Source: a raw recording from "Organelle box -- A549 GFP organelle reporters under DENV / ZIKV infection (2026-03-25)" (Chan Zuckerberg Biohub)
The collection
Live A549 human lung adenocarcinoma cells, each well carrying one GFP-tagged organelle marker, were imaged in 3D every 6 h on a spinning-disk confocal in two uninfected wells, a Dengue-virus well and a Zika-virus well, so that organelles can be compared across conditions over time.

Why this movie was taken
It is one of nine NPM1 fields from the Zika-virus well (D1); it was not chosen for what it shows and may be uneventful. Left panel: GFP-tagged NPM1, a nucleolus marker, as a maximum projection that may not span the whole cell depth. Right panel: label-free phase of the same field, one plane. Scale 0.353 µm per pixel. Only four frames, at 0, 6, 12 and 18 h after the first; filming began a few hours after virus was added (exact delay and dose not given). No channel reports which cells are infected. Cells can move, divide or detach unseen between frames. GFP is shown with gamma 0.7 and fixed contrast; the brightest parts can saturate. Bleaching, drift and focus are uncorrected. Fields of one well may overlap and are not independent replicates.

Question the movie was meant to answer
In a well given Zika virus, do the NPM1-GFP signal, the nuclei or the cells' appearance in phase change over 18 h, and if so, how and in which cells?

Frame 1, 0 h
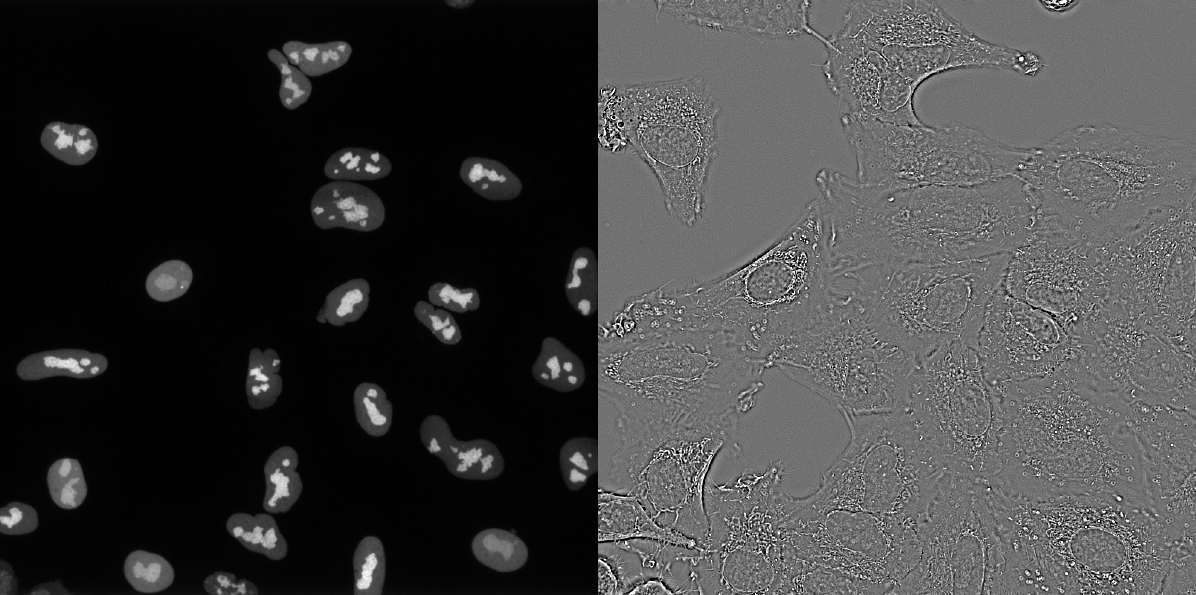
These A549 cells build ribosomes in their nucleoli, and NPM1 helps hold together the outer granular component, where pre-ribosomes mature. NPM1 forms pentamers that condense with rRNA and basic nucleolar proteins while exchanging with the nucleoplasm, so the balance between the two pools reflects rRNA supply and nucleolar stress. Zika virus replicates on ER membranes, but in other work flavivirus capsid protein also enters nucleoli. The experiment asks whether this balance, the nuclei or cell shape changes.

Most cells here keep NPM1 concentrated in one to several irregular, lobed nucleoli over a dim nucleoplasm, as expected of actively transcribing interphase cells. They are flat, spread and mostly in contact, with a few gaps. Several nuclei are indented or blebbed, which is not evidence of infection by itself.

About four cells differ: their nucleoplasm is brighter and their nucleoli fainter and lower in contrast, suggesting NPM1 has shifted outward. One of them is a narrow, drawn-out cell in phase, with a sharply outlined nucleus and dense perinuclear granules; another, near the lower edge, has a similarly conspicuous nucleus. Early infection, other stress, cell-cycle stage or reporter level could explain this. With filming already hours after virus addition, this is not an uninfected baseline.

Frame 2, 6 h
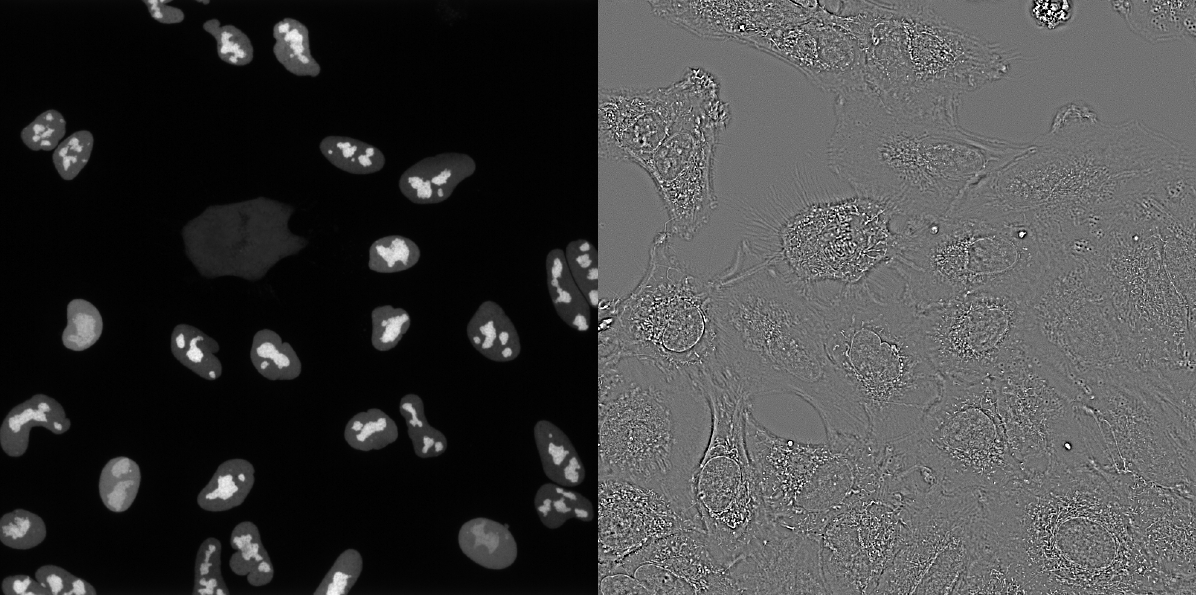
One cell is now in mitosis, probably at metaphase: its nucleolus has disassembled and NPM1 fills the whole cell dimly, diluted into the mixed nuclear and cytoplasmic volume. An irregular NPM1-poor band across its middle fits a chromosome plate seen edge-on, and in phase the cell is contracted and granular, with thin retraction fibres still holding it to the substrate. In other work, CDK1 shuts down rRNA synthesis and phosphorylates NPM1, dispersing the granular component, so infection need not be invoked.

In the isolated upper-left cell, two small nuclei with several small nucleoli replace one, probably daughters of an unseen division. These cells are still cycling.

Most other cells keep bright, lobed nucleoli. At least three probable counterparts of the cells with bright nucleoplasm and low nucleolar contrast remain, so the state appears to last for hours without obviously spreading. Two of them have conspicuous perinuclear granularity in phase; infection remains possible but unproven.

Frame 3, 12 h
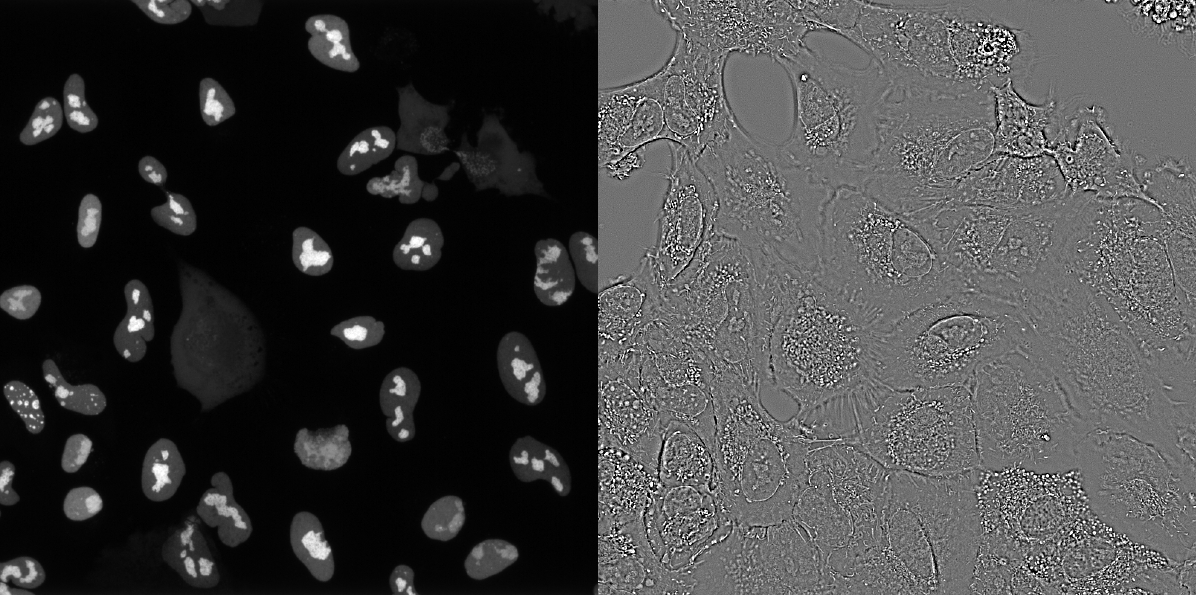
Several cells are dividing or rebuilding nucleoli. At upper right, two adjoining cells joined by a thin strand have NPM1 spread through their cytoplasm and speckled at their centres: probably sisters in late telophase, where NPM1 in other work gathers into prenucleolar bodies as rRNA synthesis resumes. Two neighbouring nuclei at left with many small NPM1 spots may be slightly later, although nucleolar stress could also fragment nucleoli. One large cell has dim NPM1 throughout; it could be the earlier mitotic cell, delayed, or another, and no chromosome plate is clear.

Below centre, a mottled nucleus has lost NPM1 contrast and is notched by a rounded, granular cytoplasmic body. Prophase is possible, but so are nucleolar stress and pressure from that body.

Cells with raised nucleoplasmic NPM1 now number about six besides this one, roughly the same share of a larger population. Two pairs, at lower left and lower right, lie near single such nuclei seen at 6 h; the lower-left two together have about that nucleus's area, so division probably explains much of the rise. The lower-right pair sits in cytoplasm packed with granules or vesicles, and the lower-left pair in contracted, sharply outlined cells with granular masses beside the nuclei. This links the nuclear state to altered cytoplasm, though infection remains unproven. Most other nucleoli remain bright and lobed.

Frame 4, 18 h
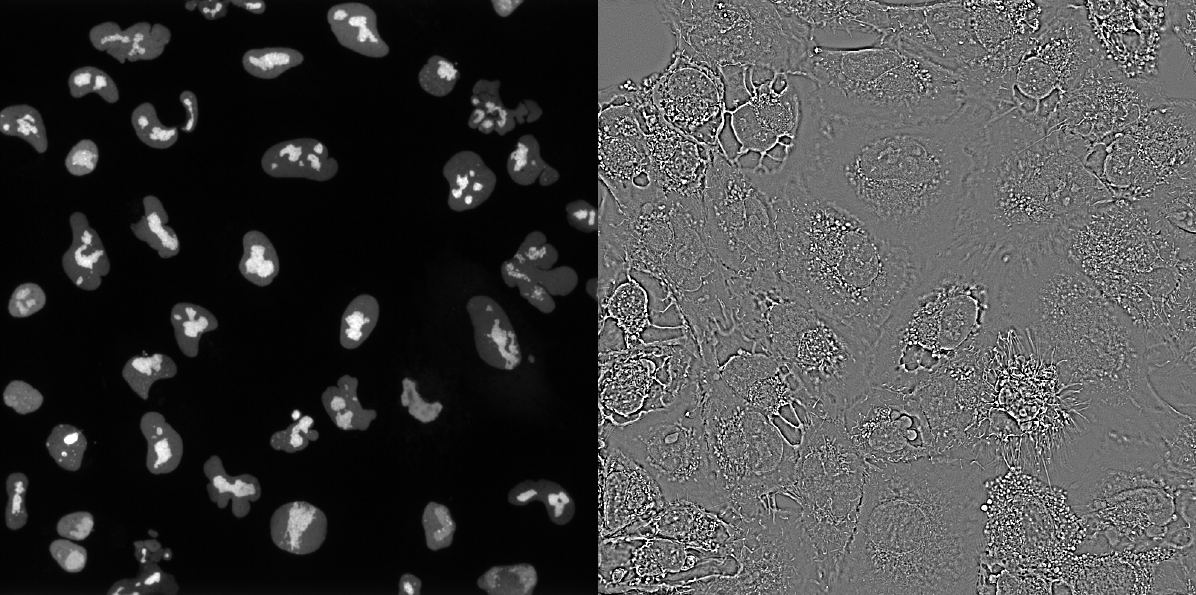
The nuclei are now widely deformed and several cells are remodelling their cytoplasm strongly. About 14 of 35 whole nuclei are clearly indented, lobed or curved, against about four of 28 at 12 h. Several wrap around a rounded granular mass, most clearly at upper left, where two curved nuclear profiles and the mass lie inside one rounded body. In other work, Zika virus builds an ER-derived replication compartment beside the nucleus and typically bends it into a bean shape (PMC8699624), so infection is a good candidate here, though unproven.

Large, sharply outlined clear compartments border cells at upper left, around the left edge and near the centre. They are probably swollen vacuoles, which Zika virus can induce (PMC6971992), but some may be gaps between contracting cells.

Raised nucleoplasmic NPM1 with weak nucleolar contrast appears in about eight mostly oval nuclei, nearly the same share as before. All lie in strongly granular or vacuolated cytoplasm, but the reverse fails: the vacuolated central cell keeps bright nucleoli.

Right of centre, a contracted cell bristling with retraction fibres has a crescent nucleus with nearly uniform NPM1. It is probably dying; mitosis would spread NPM1 through the cytoplasm. Two other nuclei, below centre and at lower left, look fragmented. No cell is clearly mitotic. Lobed nuclei near the former telophase pair may be their daughters. Most nucleoli remain intact.

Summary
A549 cells concentrate NPM1 in nucleoli, where it condenses with rRNA and helps ribosomes mature; its spread into the nucleoplasm can report nucleolar stress, mitosis or reporter level. At 0 h most nuclei had bright, lobed nucleoli, while about four of 24 had brighter nucleoplasm and weaker nucleolar contrast. This state was still present at 6 h (three of 28), 12 h (about six of 35) and 18 h (about eight of 44), so its share stayed near 10–20% as the population grew. The cells kept cycling: one was probably in metaphase at 6 h, and a probable telophase pair at 12 h had dispersed NPM1 with central speckles, consistent with nucleolar rebuilding. Cytoplasm and nuclear shape changed later. At 12 h a lower-right pair was packed with granules or vesicles, and lower-left cells had contracted around granular masses. By 18 h several cells bordered large, sharply outlined compartments, probably vacuoles, and about 14 of 35 whole nuclei were indented, lobed or curved, against one to four earlier. One contracted cell with a crescent nucleus was probably dying. Most nucleoli remained intact.

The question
Yes for nuclei and phase; little for NPM1. Low nucleolar contrast was already present at 0 h and did not become proportionally more common. These cells' total NPM1 signal was similar to their neighbours', which favours redistribution over reporter level, though a projection limits this. They lay in unusually granular or vacuolated cytoplasm throughout, but many altered cells kept bright nucleoli. In other work Zika virus lowers nucleolar NPM1 relative to nucleoplasm in neural progenitors (PMC5709411); yet a few such nuclei also occur in uninfected fields, so the state is not specific. Nuclear deformation is the clearer difference: at 18 h a second Zika-well field had 12 of 26 deformed nuclei, while four uninfected fields had 0–3 each, about 8% overall. None of those four showed such extensive vacuolation, which was also much milder in the second Zika field. This fits an effect of infection, but with one Zika well and no infection marker it cannot be assigned to infected cells.

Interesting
1. Several nuclei curve around rounded granular masses at 18 h, most clearly at upper left. A Zika replication compartment typically makes the adjacent nucleus bean-shaped (PMC8699624), but an engulfed cell or cell contraction is also possible. Deformation is fairly certain, its cause unknown. Staining dsRNA or NS3, ER and plasma membrane in 3D would discriminate.

2. Adjacent pairs at lower left (12 and 18 h) share raised nucleoplasmic NPM1, and at 12 h their summed area matched the single such nucleus at 6 h. Sisters may inherit a nucleolar state or reporter level. Confidence is moderate at best because division was unseen. Imaging every 10 minutes, with total NPM1, nascent rRNA and viral antigen measured, would test this.

3. Some nuclei look incompletely separated or fragmented: at 12 h a thin NPM1-containing thread joins two nuclei at upper left, and at 18 h several right-hand nuclei are deeply lobed, some with apparent small fragments. Faulty mitosis could produce this, as Zika virus does in neural progenitors (PMC5180086), but A549 nuclei already varied at 0 h and projection can merge neighbours. Confidence is low to moderate. Tracking histone and lamin markers in infected and uninfected wells would test it.

